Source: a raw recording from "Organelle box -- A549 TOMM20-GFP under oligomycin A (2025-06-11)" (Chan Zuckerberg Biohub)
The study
Live, uninfected A549 human lung adenocarcinoma cells, endogenously GFP-tagged at TOMM20 (mitochondrial outer membrane), were given oligomycin A (0.5 or 5 µM), which blocks mitochondrial ATP synthase, or DMSO vehicle. Filming began about 3 h or 21 h after treatment, with nine fields per condition.

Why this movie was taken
It is one field of the 5 µM, 21 h condition, part of a collection comparing dose and treatment time with vehicle; it was not chosen for what it shows. Four panels show one field: top left, TOMM20-GFP; top right, brightfield, one plane; bottom left, nuclear stain; bottom right, merge (GFP green, nuclear stain magenta). Spinning-disk confocal, 0.349 µm per pixel. Only 3 frames, at 21, 22 and 23 h after treatment, so cells can move, divide or detach unseen between them. The drug was added before filming, so there is no untreated frame here. GFP is a maximum projection that may miss part of the cells' depth. Fluorescence is reduced in size, with gamma 0.7 and fixed contrast; the brightest parts can saturate. Bleaching, drift and focus are uncorrected. Fields of one well may overlap and are not independent replicates.

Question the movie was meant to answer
What do the mitochondrial network, nuclei and cell shape look like 21 to 23 h after 5 µM oligomycin A, and does anything change between frames?

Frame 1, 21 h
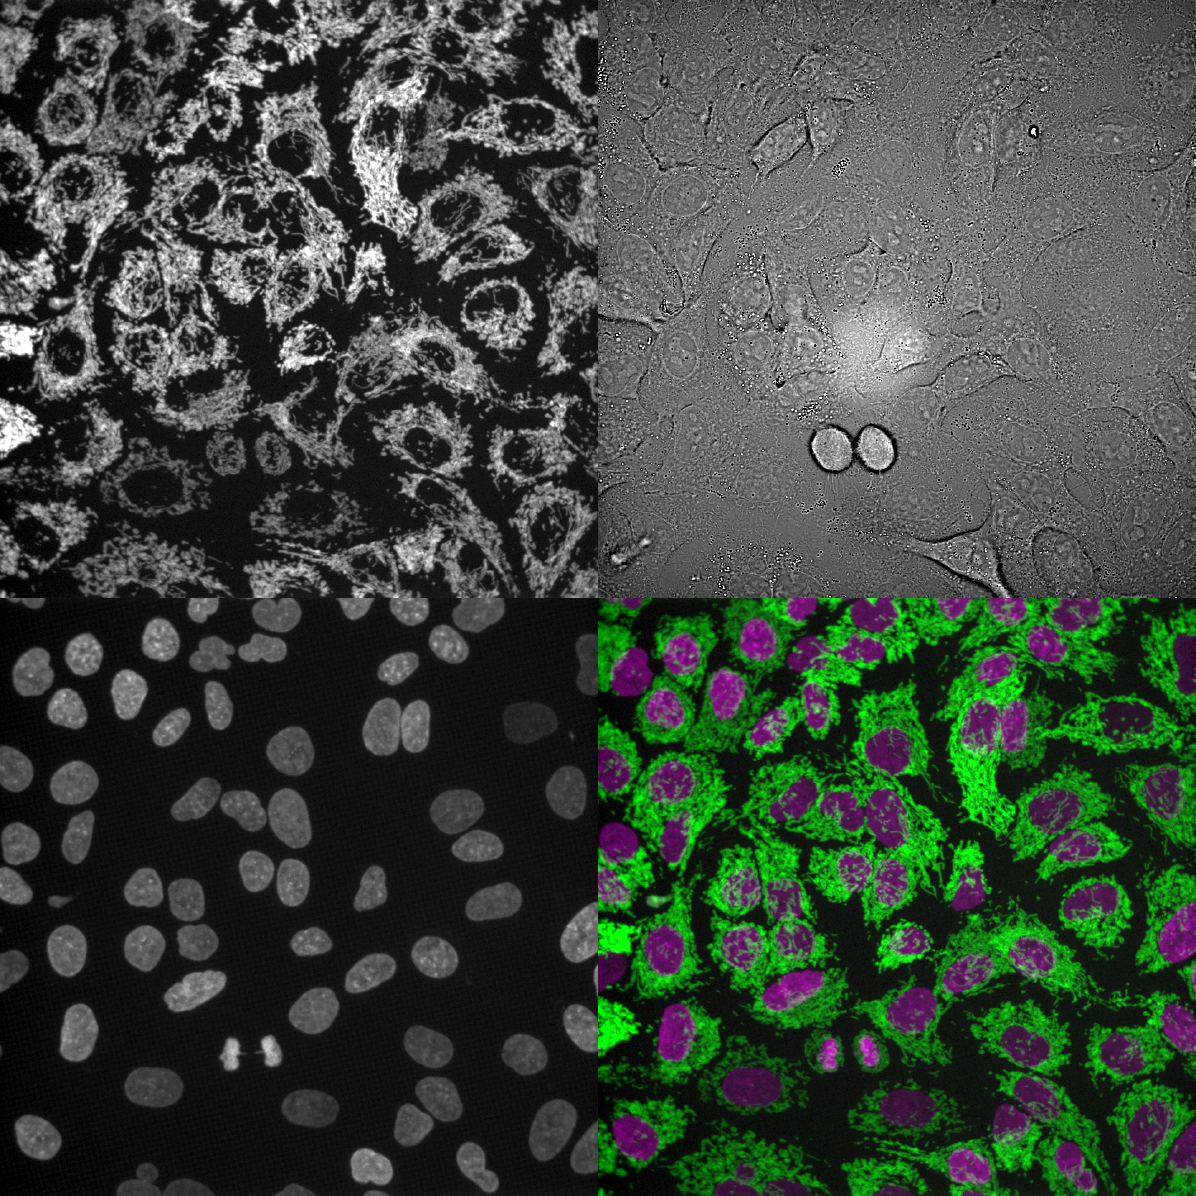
These A549 lung carcinoma cells carry GFP on TOMM20, a receptor of the outer-membrane protein import complex, so the signal maps mitochondrial shape and abundance but not membrane potential or ATP output. Normally the respiratory chain pumps protons out of the matrix, and ATP synthase makes ATP as they flow back. Oligomycin A blocks that return path through the synthase's membrane-embedded Fo part, which in other work slows respiration, raises the potential and shifts ATP production to glycolysis. The experiment asks whether mitochondrial form, nuclei and cell shape withstand this.

After 21 h, the population is largely attached and spread, with mostly smooth, oval nuclei. Mitochondria still form dense networks around the nuclei, with threads and short rods reaching outward, so the block has not reduced them to uniform fragments. A vehicle field at the same time also has thread-like networks and some lobed nuclei, so the few lobed nuclei here need not come from the drug. One cell is finishing division: two rounded daughters each hold compact chromatin, about 8 µm apart. A thin DNA thread reaches inward from each mass, with about 2 µm of undetected DNA between the tips. These are probably trailing chromosome arms or a chromatin bridge that has broken or thinned below detection. At least this cell therefore had enough ATP to separate its chromosomes, probably from glycolysis, which A549 cells use heavily.

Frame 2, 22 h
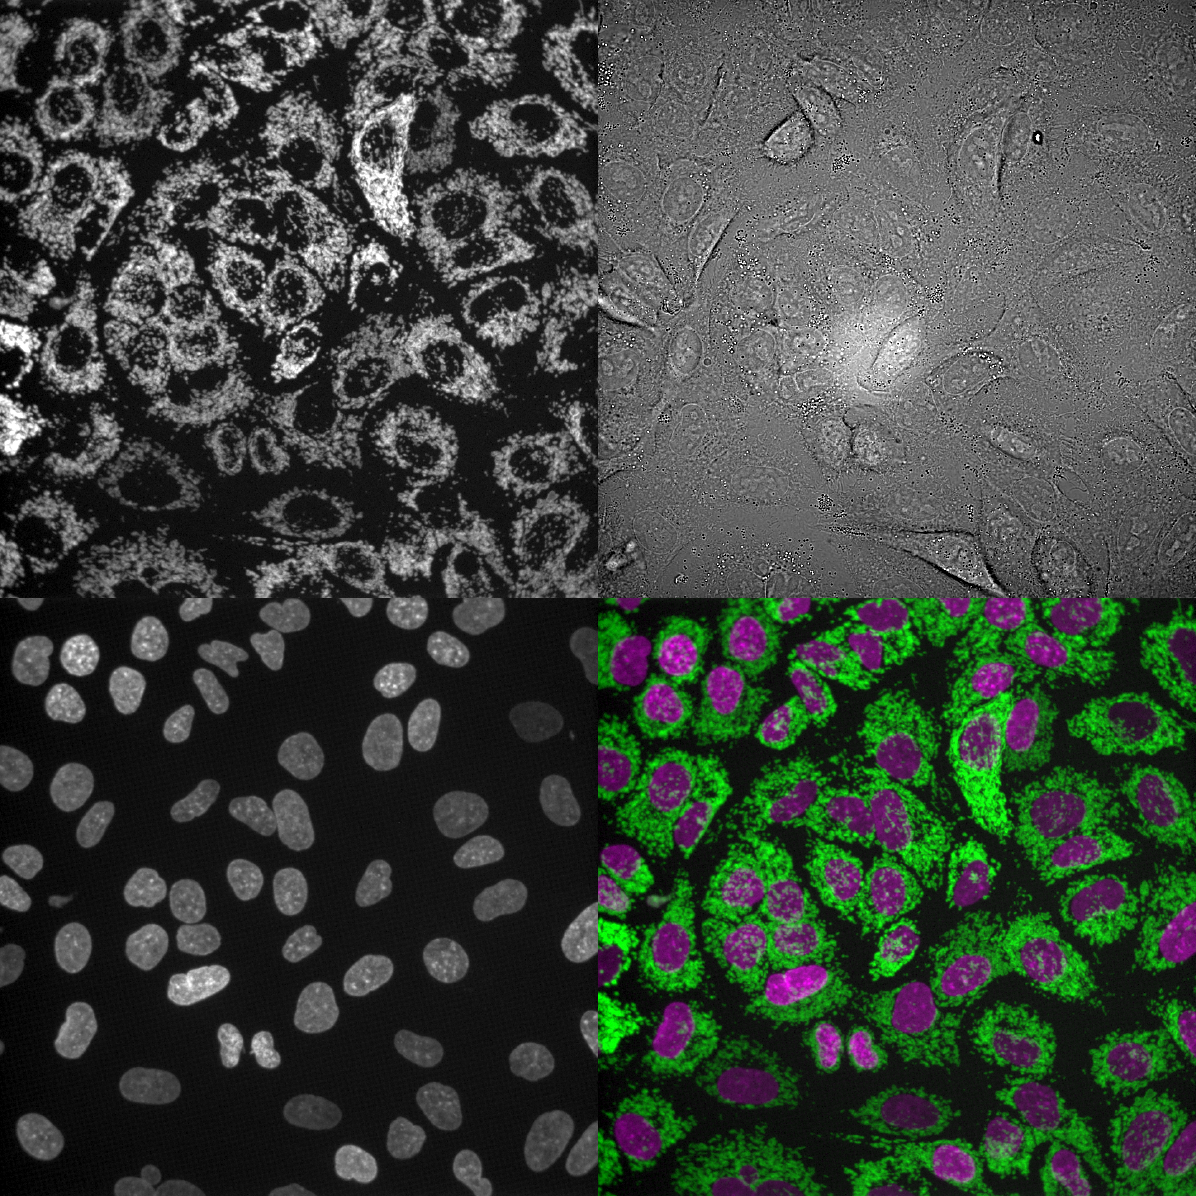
Within this hour, mitochondria across most of the field shift from threads to short rods and dots, so fission now probably outweighs fusion. Isolated pieces shorten from a median of about 2.4 to 1.7 µm. Mitochondria still surround the nuclei, and the brightest elongated cell keeps a denser, more thread-like network. In other work, blocking ATP synthase can itself induce fragmentation (PMC11089353). Oligomycin triggered cleavage of the fusion protein OPA1 in respiration-dependent RPE1 cells but not in glycolytic ones (PMC4021475), and AMPK acting on MFF promotes DRP1-driven fission under energy stress (PMC11451547). But this change is not specific to the drug: isolated mitochondria in a vehicle field filmed over the same hour shorten by a similar amount, although several of its cells keep threads. Illumination, nuclear dye or culture stress during filming is therefore the simplest shared cause; oligomycin might add to it. A focus shift might blur threads, but would not readily turn them into discrete dots.

The cells remain attached, nearly all hold their mitochondrial territory, and interphase nuclei stay largely intact, so fragmentation is not accompanied by widespread death or retraction. The two daughters have flattened, and their chromatin has loosened into lobed nuclei. A short DNA stub still points inward from each, with no detectable bridge between them.

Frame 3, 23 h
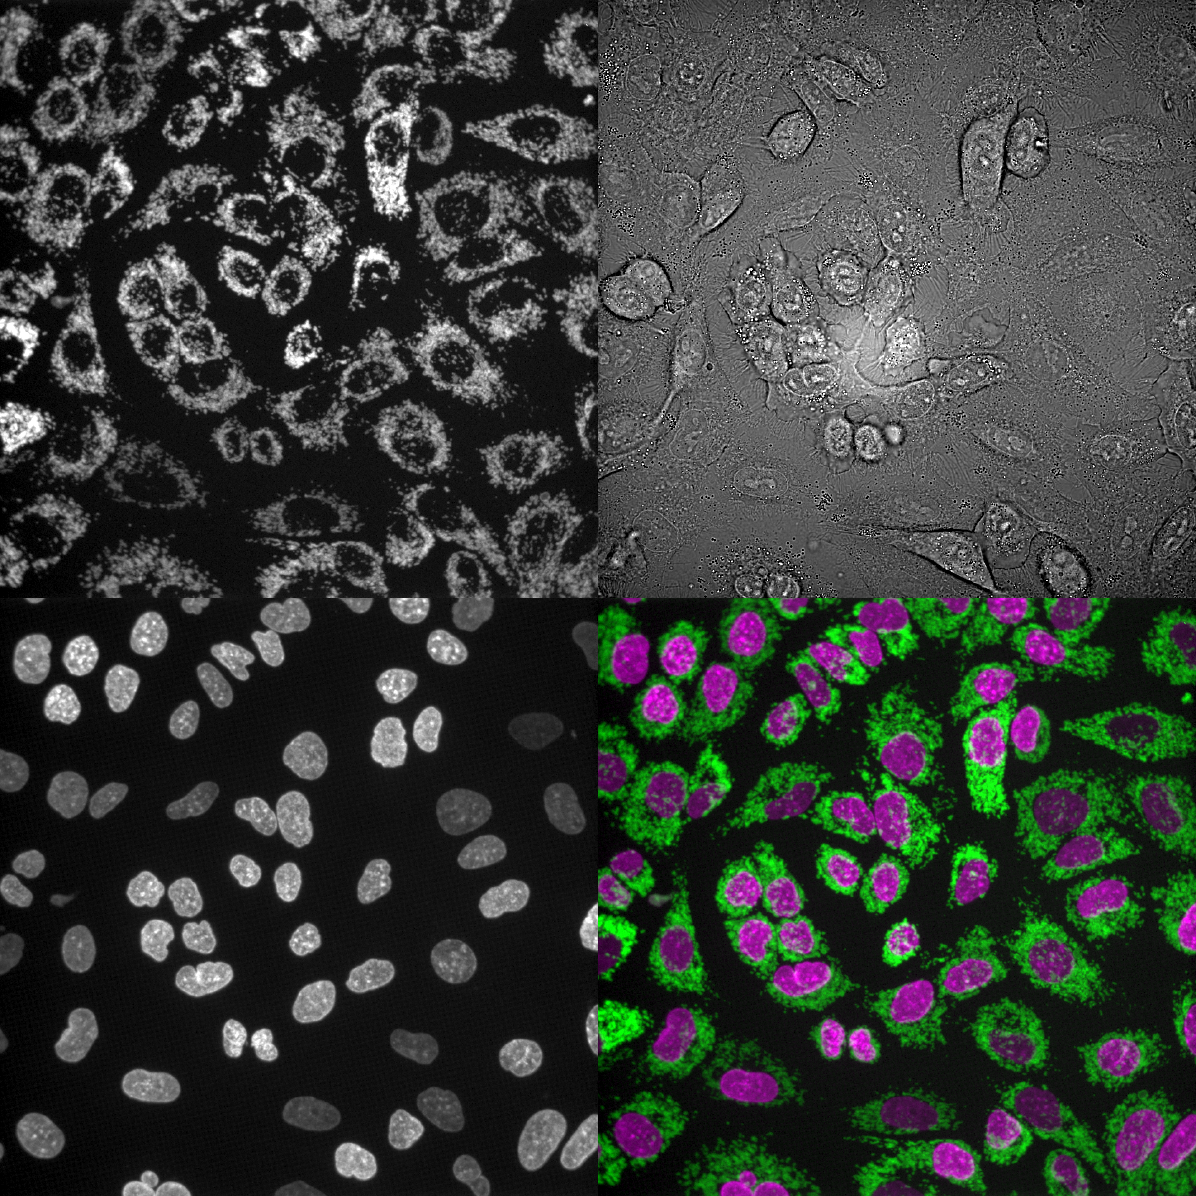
Many cells are now losing their spread shape: about two in five lose over a fifth of their mitochondrial territory in this hour. In the central cluster, cell bodies draw in and thicken, gaps widen, and mitochondria are carried into tight collars around the nuclei. The brightest elongated cell shortens its tapered end, and its mitochondria now look granular too. Retraction on this scale probably means actomyosin tension is outpulling weakening adhesions, so some contractile capacity remains. The blocked synthase is not required: vehicle cells filmed identically also retract by their third frame, modestly in a field 21 h after treatment and strongly in a 3 h one. Imaging, dye or culture stress therefore fits best, with a drug contribution possible but unproved.

Many nuclei in retracting cells become smaller, brighter and more textured, but about half of the cells that stay spread gain nuclear stain as well. Summed stain per nucleus rises about 1.3-fold, so shrinkage alone does not explain it; further dye uptake or brighter binding is likely, and early chromatin condensation could contribute. Vehicle nuclei brighten too. Nuclei have not broken into apoptotic fragments, so death is not established. The response is uneven: several outer cells stay spread, and one with a very dim nucleus keeps a tapered, spindle-like form.

The daughters have drawn back into compact, rounded cells, reversing their flattening. Beside them lies a small round body without stained DNA or visible mitochondria, possibly a bleb.

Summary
ATP synthase normally lets protons back into the matrix to make ATP; oligomycin A blocks that return, so these A549 cells probably relied largely on glycolysis. TOMM20-GFP reports outer-membrane shape and abundance, not potential or ATP. At 21 h, the cells were mostly spread, with smooth oval nuclei and dense perinuclear mitochondrial networks sending out threads and rods. One cell was finishing division, with a thin DNA thread reaching from each daughter toward the other but no detectable join. By 22 h, mitochondria across most of the field had become short rods and dots, implying that fission outweighed fusion, while most cells stayed spread. By 23 h, about two in five cells, especially in the central cluster, had clearly drawn in, packing granular mitochondria around their nuclei; nuclear stain rose in retracting cells and in about half of those that stayed spread. The daughters flattened at 22 h and rounded up again by 23 h. Fragmentation thus came before the widest retraction. This order fits organelle stress leading to weakened adhesion, but does not prove that one caused the other.

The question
The movie answers the descriptive question clearly, but does not tie the changes to oligomycin. At 21 h, networks are largely thread-like, nuclei intact and cells spread. Between 21 and 22 h, mitochondria fragment in most cells; between 22 and 23 h, many cells retract and many nuclei brighten, without clear apoptotic fragmentation. Vehicle fields filmed identically argue against a drug-specific cause. At 21 to 23 h, vehicle mitochondria also shorten, some cells retract (about a quarter, against two in five here), and nuclear stain rises; in a vehicle field filmed from 3 h, about three quarters retract by the third frame. Illumination, dye or culture stress shared by all wells is the likeliest main cause, with a drug contribution to its size unresolved. The clearest sign of a drug effect lies earlier: in a 5 µM field, mitochondria are already mostly granular in the first frame at 3 h, when a vehicle field is thread-like, so cells may have rebuilt networks by 21 h. Each condition was compared in only one or two fields, so this needs replicate wells and unilluminated controls. Rates, reversibility and eventual cell fate remain unknown.

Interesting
Nuclear stain rises in many cells by 23 h whether or not they retract, while several others, including a tapered cell with the dimmest nucleus, barely change. Initial stain did not clearly predict which cells retract, so the idea that dye-loaded cells are more light-sensitive gains no support within this field. Summed stain rises, so uptake may outpace efflux in some cells; a side population of about 6% of A549 cells is rich in the exporter ABCG2 (PMC6000669). Confidence is low. An ABCG2 inhibitor, volumetric imaging, and dye-free or unilluminated fields would test this.

The brightest elongated cell kept a more thread-like network at 22 h, when most others had fragmented. Its greater mitochondrial mass or stronger fusion might delay fission; crowding in projection could also hide dots. Confidence is low. Correlating TOMM20 level with fragmentation time across many cells, alongside OPA1 processing, would test this.

The paired DNA threads at 21 h are clear, short stubs remain at 22 h, and both daughters later have lobed nuclei. A broken bridge or trailing arms may have deformed them, but aneuploid cancer lines often show such errors, and lobed nuclei also occur in vehicle, so a drug link is a guess. Frequent imaging of H2B-labelled divisions with and without oligomycin would test it.

